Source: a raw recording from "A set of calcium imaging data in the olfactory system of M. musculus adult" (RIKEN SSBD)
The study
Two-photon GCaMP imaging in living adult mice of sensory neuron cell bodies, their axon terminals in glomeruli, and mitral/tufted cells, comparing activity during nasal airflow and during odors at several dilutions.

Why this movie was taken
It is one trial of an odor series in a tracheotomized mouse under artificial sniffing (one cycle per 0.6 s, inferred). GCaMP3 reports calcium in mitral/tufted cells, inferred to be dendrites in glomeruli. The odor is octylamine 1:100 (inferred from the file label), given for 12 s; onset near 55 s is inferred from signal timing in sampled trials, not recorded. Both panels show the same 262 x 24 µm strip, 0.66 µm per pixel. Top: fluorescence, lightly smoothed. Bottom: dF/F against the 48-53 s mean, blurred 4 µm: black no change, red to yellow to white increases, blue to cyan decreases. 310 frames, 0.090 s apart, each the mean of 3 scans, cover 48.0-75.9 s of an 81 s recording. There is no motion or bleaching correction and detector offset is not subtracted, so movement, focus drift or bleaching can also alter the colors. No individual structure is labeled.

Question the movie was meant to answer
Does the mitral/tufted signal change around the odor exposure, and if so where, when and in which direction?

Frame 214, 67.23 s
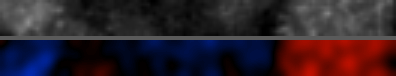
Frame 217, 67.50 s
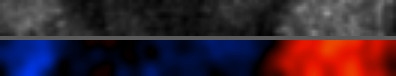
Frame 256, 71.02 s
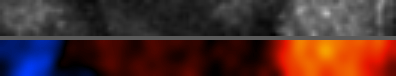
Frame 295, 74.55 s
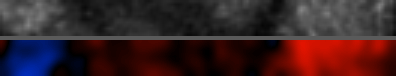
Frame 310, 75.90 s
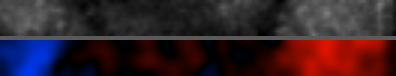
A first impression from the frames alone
A second, seconds-long far-end response starts about 12 s after odor onset, when the odor should stop. Seen: the far end has decayed to about 5% above baseline by 65-66.8 s, then climbs across nearly its whole territory from about 67.0 s to 60-65% at 68.3-69.0 s, and is still raised at 75.90 s. The bright patch starts falling at the same time. The interval from the 55.04 s jump is close to 12 s, the stated odor duration and about 20 sniffs, so the split starts at nearly the same sniff phase as onset. This suggests that the trigger is clean air replacing odor. Inference: the cause could be (a) an OFF response by release from inhibition, (b) sensory neurons leaving saturation, depolarization block or deep adaptation as a sticky amine clears, so that falling concentration re-excites them, or (c) a valve or pressure change at odor end. The background does not predict a late rise. The earlier notes report the same split in three repeat trials.

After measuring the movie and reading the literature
One smell patch lights again when odor ends
In one patch of a mouse's smell-processing center, activity that had faded away during a 12-second strong odor came back strongly about 12 seconds after the response began, when the odor should have ended, in four of four trials of the same field.

The tests that would settle the cause could not be run: no solvent-only trial, varied odor duration, weaker dilution, sensory axon recording or odor sensor was available. What follows is one glomerulus-like territory, seen in four of four trials of the same field.

A glomerulus usually answers an odor while the odor is there. This one answers twice. The far end jumps at 55.04 s, sags almost to baseline by 65 s, and climbs again from about 67.2 s to 0.62 of its first peak. Three other trials give 0.51-0.60, and the four intervals are 11.9-12.2 s, matching the stated exposure. The rise is over ten times the largest pre-odor change.

Neither a whole-field change nor averaging could make this. The bright patch falls about 30% below its pre-odor level, the far pattern matches the first response, and far and bright positions do not jump. Fits for the dim patch between are unclean, and axial motion cannot be tracked.

The sniff rhythm adds evidence. Before odor the far end hardly follows the 0.6 s sniff. During odor it follows strongly, its lag behind the middle strip growing from 142-165 to 305-323 ms, then 344-381 ms late in the rebound. The step across the offset itself is only 3-41 ms. Detrending and fluorescence level do not explain the slide.

I favor, at about 42%, that concentrated octylamine drove this glomerulus's sensory neurons into adaptation, saturation or partial block and that falling concentration excites them again with each sniff. That is inference, with measurements against it: the ripple persists at the trough, and after 68 s it grows while the mean falls, where clearance should shrink it. Release from inhibition is close behind at 35%: the bright patch falls 0.3-0.5 s before the far end rises in all four trials. Yet the bright patch was already near baseline, and the middle strip recovers only after the far end. Pressure change is less likely, but sensory glomeruli elsewhere respond to it at odor removal, and the middle ripple is smaller after odor than before.

The nearest paper I opened, PMC3578271, reports OFF responses in 2% of responding glomerular regions; another reports occasional mitral off-responses. Left as possibly new is onset, sag, rebound and later sniff phase together in one mitral/tufted territory. The likely source paper (Iwata and colleagues, 2017, inferred) could not be opened, and its Figure 5 or S5 may plot these trials.

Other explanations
Release from inhibition in the bulb (about 35%). For: the bright patch's fall leads the far rise by 0.3-0.5 s in 4 of 4 trials, and the middle strip, below baseline at 63-67 s, recovers. Against: the middle strip recovers 0.5-1.1 s after the far rise; the bright patch is already near baseline at 65-67 s; release alone would not explain 8 s of sniff-locked signal in a territory without airflow ripple, unless it uncovers hidden airflow input.

Desorbing odor or contaminant at valve switching, without recovery from block (about 12%). For: slow and sniff-locked. Against: the bright patch, which responds to this odor, shows no late rise.

Pressure or airflow change at switching (about 8%). For: PMC6768483 shows such responses in sensory glomeruli; the middle ripple is smaller after odor than before, so airflow may not be fully unchanged. Against: the far end has almost no airflow ripple beforehand and the bright patch loses its ripple. No solvent trial.

Focus, motion, averaging or display artefact (about 3%). Against: opposite signs in two regions, same far pattern as the odor response, no far or bright jump, four repeats. Axial motion not trackable; shift fits for the dim patch are unclean.

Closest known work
Nearest opened: PMC3578271 (passages read), mouse bulb two-photon imaging; OFF responses in 3% of responding juxtaglomerular cells and 2% of 91 responding glomerular regions; varied duration tied cellular OFF responses to odor end. Same: calcium rise at odor end in a glomerulus. Left as new: in one mitral/tufted territory, 4 of 4 trials, an ON response that sags, then rebounds, with a sniff phase that becomes later. Not seen in the passages read.

PMC4219419 (passages read): mitral cells occasionally show off-responses with long odors. Differs: no glomerulus-wide rebound or sniff phase in those passages.

PMC6768483 (passages read): lateral-bulb sensory glomeruli respond at odor removal, mainly at 0.1% odor; clean-air and vacuum trials point to pressure. Differs: sensory axons, weak odor.

PMC4585128 (passages read): habituation after 30 s odor assigned to the periphery; cites Lecoq 2009, not opened. No rebound in the passages read.

PMC3610170 (passages read): apparent offset responses in awake mice follow sniff bursts. Differs: fixed artificial sniffing here.

PMC8127944 and PMC11908152 (passages read): no match found. PMC5517565 (opened, searched words absent). PMC12506969 (passages read): airflow background.

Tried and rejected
Whole-field brightness change: rejected, bright patch and far end move oppositely. Lateral motion: no far or bright jump at 67 s; dim-patch fits unclean. Repeated frames: none. Saturation: none in the far end during the rebound; 4-6% in the bright patch at first peak. Phase slide from a wrong sniff period: rejected, the middle strip and bright patch hold phase. Phase slide from detrending: a fixed-phase ripple added to the real far trend returns within 5 degrees (about 8 ms), and trend-only amplitude is 0.3-1.8 units. Phase slide from fluorescence level: rejected by level-matched windows. Averaging: each frame is the mean of 3 scans (0.09 s) and the 4 um blur affects only the map; neither can create an 8 s rise or an opposite-sign fall, though the blur makes sub-blocks dependent. Excerpting: the 48-75.9 s window hides the end of the decay. One script failed on a function argument and was rewritten.

